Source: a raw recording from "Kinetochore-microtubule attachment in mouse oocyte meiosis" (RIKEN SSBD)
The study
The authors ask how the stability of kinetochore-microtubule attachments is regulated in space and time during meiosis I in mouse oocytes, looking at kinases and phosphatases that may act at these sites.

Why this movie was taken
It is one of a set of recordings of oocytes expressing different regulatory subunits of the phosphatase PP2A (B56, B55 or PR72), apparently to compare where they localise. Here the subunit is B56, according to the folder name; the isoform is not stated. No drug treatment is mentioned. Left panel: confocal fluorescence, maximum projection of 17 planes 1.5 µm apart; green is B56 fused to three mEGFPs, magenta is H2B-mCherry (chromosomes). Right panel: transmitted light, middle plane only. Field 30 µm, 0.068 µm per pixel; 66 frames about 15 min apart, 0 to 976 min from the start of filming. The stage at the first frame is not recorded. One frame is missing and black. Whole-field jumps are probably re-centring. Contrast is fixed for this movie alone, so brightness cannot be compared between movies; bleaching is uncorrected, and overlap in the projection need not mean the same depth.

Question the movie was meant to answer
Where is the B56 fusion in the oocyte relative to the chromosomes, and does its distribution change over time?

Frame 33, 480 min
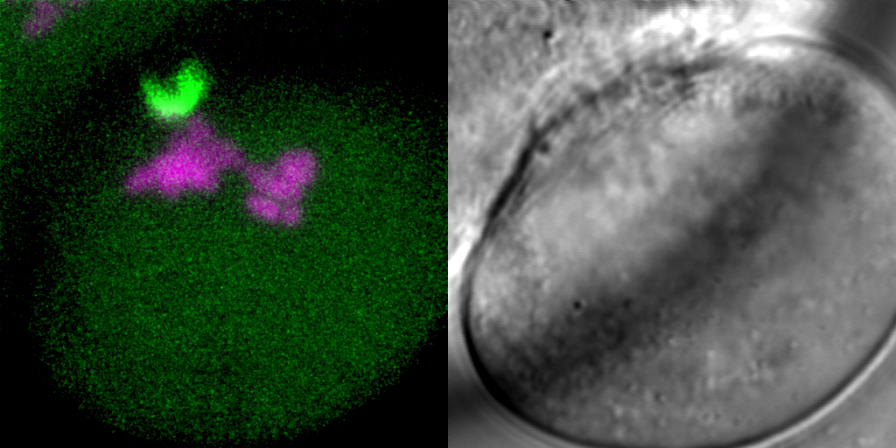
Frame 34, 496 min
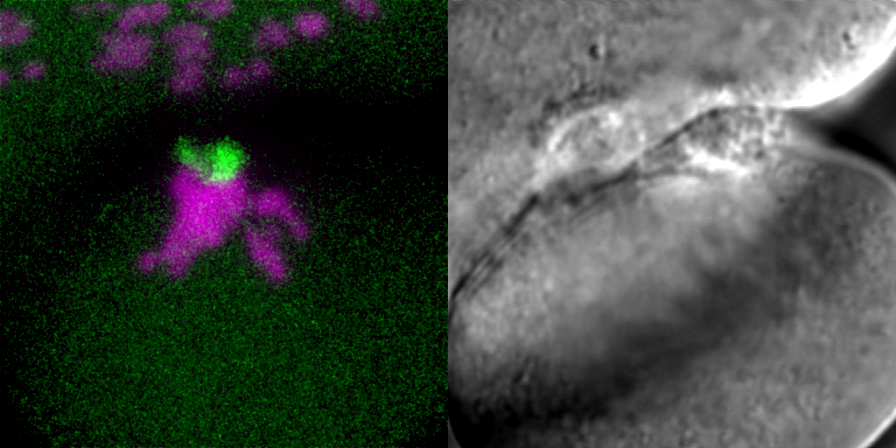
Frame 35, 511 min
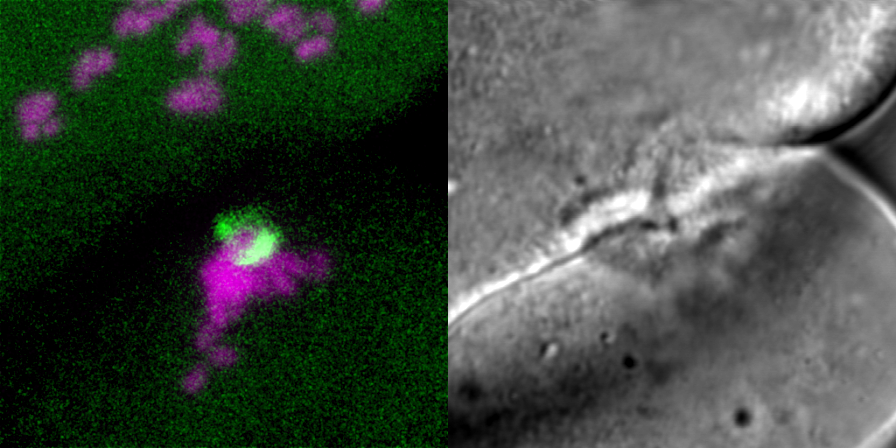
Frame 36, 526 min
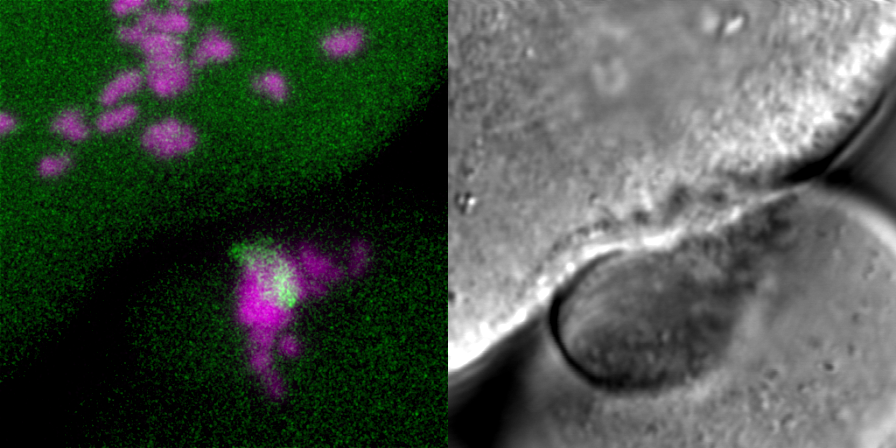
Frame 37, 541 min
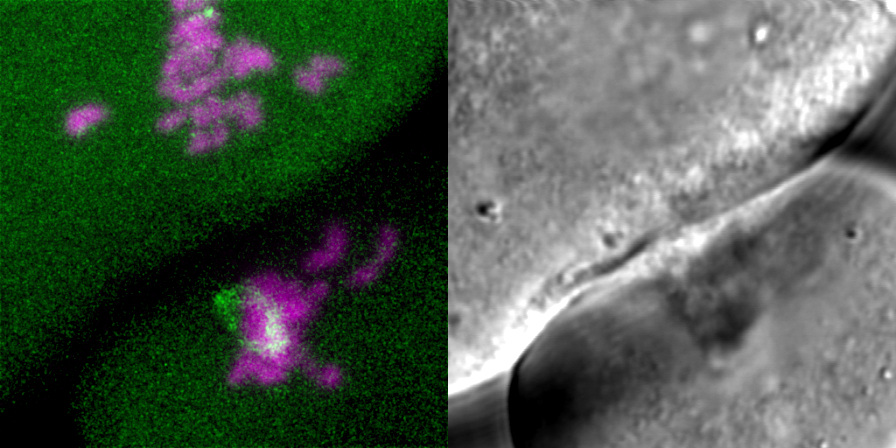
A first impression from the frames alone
The B56 midbody structure appears to open into a larger hollow ring kept by the polar body, instead of only shrinking. Seen: the signal is a compact cup about 4 µm across at 480 min, a tilted ring of 4 to 5 µm at 511 min, and at 556 min a thin, open, chromatin-free ring at least 5 by 6 µm, separated from the oocyte by a signal-poor gap. It dims as it widens. Known: a midbody normally narrows until abscission, and mouse oocyte midbodies have a ring and cap structure. Inference: after sealing, the ring may relax, or B56 may move onto a cap, a membrane-bound remnant or a vacuole in the polar body. Turning from edge-on to face-on explains part of the change, but a face-on ring wider than the earlier cup also fits real expansion.

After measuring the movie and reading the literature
Division-bridge remnant looks wider beside one polar body
In one of four mouse egg cells, the bright phosphatase-labelled remnant of the bridge to the polar body looked like a longer, hollow, dimmer ring over about 75 minutes, but flattened images cannot show whether it truly grew.

Two limits come first. The test that would settle this, the ring's circumference in the raw z-stack, cannot be run on a maximum projection. And a control went against it: in two sister B56 oocytes the midbody's apparent length varies 1.71-fold (L20) and 2.19-fold (L17) without opening, more than the 1.35-1.4-fold gain seen here.

When a mouse oocyte expels its first polar body, the bridge between the cells narrows to a midbody. Here strong B56 signal marks that place. In 1 of 4 B56 oocytes it looks as if it opens into a larger hollow ring.

As a projected change this is confirmed. The object is tracked from 480 to 571 min. Its long axis is about 4.4 um in three frames, then 5.6, 6.0 and 6.2 um at 526, 541 and 556 min; the 526 min value is threshold-sensitive. The lumen's green level falls from 110 to 32, near its surroundings, and the rim stands above control positions at 34-36 of 36 angles. It dims, and its projected distance from the egg rises from 4.4 to 9.6 um. Only the lumen is chromatin-free: 39% of the rim overlaps chromatin. Transmitted light shows a dark rim in the same place, but local texture makes that weak support.

Whether the ring grew cannot be told. A flat, circular ring keeps its long axis at any tilt, so turning alone would not do it; and this object dims as it lengthens. But an oval, cup-like or sleeve-like object could lengthen in projection by turning, and the field was being re-centred just then, so clipping in z is possible. I put real enlargement at about 0.45.

Cause is untested. This oocyte had a chromatin thread pointing to the midbody at 450-465 min, and chromatin overlapped the ring later, so trapped chromatin or a failing polar body are possible triggers. Abscission, and position inside the polar body, are inferred.

Clear opening was seen in 0 of 3 other B56 movies. L20 keeps a bar in the gap between cells; L17 and L21 leave the field early.

The nearest paper opened, PMC10654508, describes the ring, its polar-body-facing cap, and a remnant between the cells with no further change in MKLP1-GFP morphology. I found no report of the ring widening. The source article's full text was not available. The result is a single case worth checking in the raw stack.

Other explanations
1. Turning of a constant ring-plus-cap, oval or sleeve-shaped object, with or without clipping at the stack's top or bottom. For: 17-plane projection, re-centring at these times, cup then edge-on then open views, known ring-cap shape (PMC10654508), and 1.7-2.2x apparent length changes in L20 and L17. Against: long axis about 4.4 um in three frames then 5.3-6.2 um in three differently tilted ones, with falling peak. About 0.45.
2. B56 outlines a vesicle, vacuole or bleb of a failing polar body. For: rounded dark body in transmitted light at f36 and a dark rim with light centre at f38, only about 2 SD of local texture. Against: a shell should not leave so dark a lumen in a maximum projection; no membrane label. About 0.2; overlaps with real enlargement.
3. Trapped chromatin stretched or dragged the ring. For: a chromatin thread points to the midbody at f31-32 and chromatin overlaps the ring at f35-37. Against: nothing tests cause. About 0.3 as the trigger if enlargement is real.
4. A separate structure replacing the midbody: continuous track argues against; below 0.05, although 15 min gaps remain.
5. Noise, bleed-through or display contrast: rim above controls at 34-36 of 36 angles and it does not follow H2B at f38; below 0.02.

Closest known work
Nearest opened: PMC10654508. The mouse meiotic midbody has a ring plus a MKLP1/RACGAP1 cap bulging to the polar body; the cap resolves by late telophase, and at metaphase II MKLP1-GFP lies between egg and polar body "with no further observable changes in its morphology". Same: site, ring/cap form, persistence into meiosis II. Left as new, if real: lengthening and hollowing of the ring, and its displacement from the egg, seen with B56 in 1 of 4 oocytes.
PMC13689505 (opened, passages), review: remnant stays near the cortex between egg and polar body; no widening in passages read.
PMC7108865 (opened, passages): cites Bastos 2014 for KIF4A-PP2A-B56 at the anaphase central spindle, so B56 near the midzone is a known kind of localisation; not oocytes.
PMC7072534 (opened, passages): B56 in mouse oocytes; no midbody in the passages returned.
PMC7760350 (abstract opening only): ascidian polar-body midbody remnant and tethering.
PMC8699595, PMC4855533 (abstract openings only): chromatin in the bridge delays abscission.

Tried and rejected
Against or not supporting the reading: sister-oocyte length varies 1.71x (L20) and 2.19x (L17) with no opening; length against peak is not significant there (Spearman -0.20, p=0.58; 0.31, p=0.54); f36 size is threshold-sensitive (3.10-5.38 um); no closed hole at f36-38 by automatic filling; flux rises slightly from f37 to f38 (858 to 969).
Rejected measurements: ellipse fits to the brightest radius at f33-36 (captured by the cup or interior signal); the f39 ring (cut by field edge); first-pass f39 threshold (picked up egg cytoplasm); B55/PR72 detections (noise level).
Withdrawn after a check: the claim that transmitted light clearly corroborates the ring.

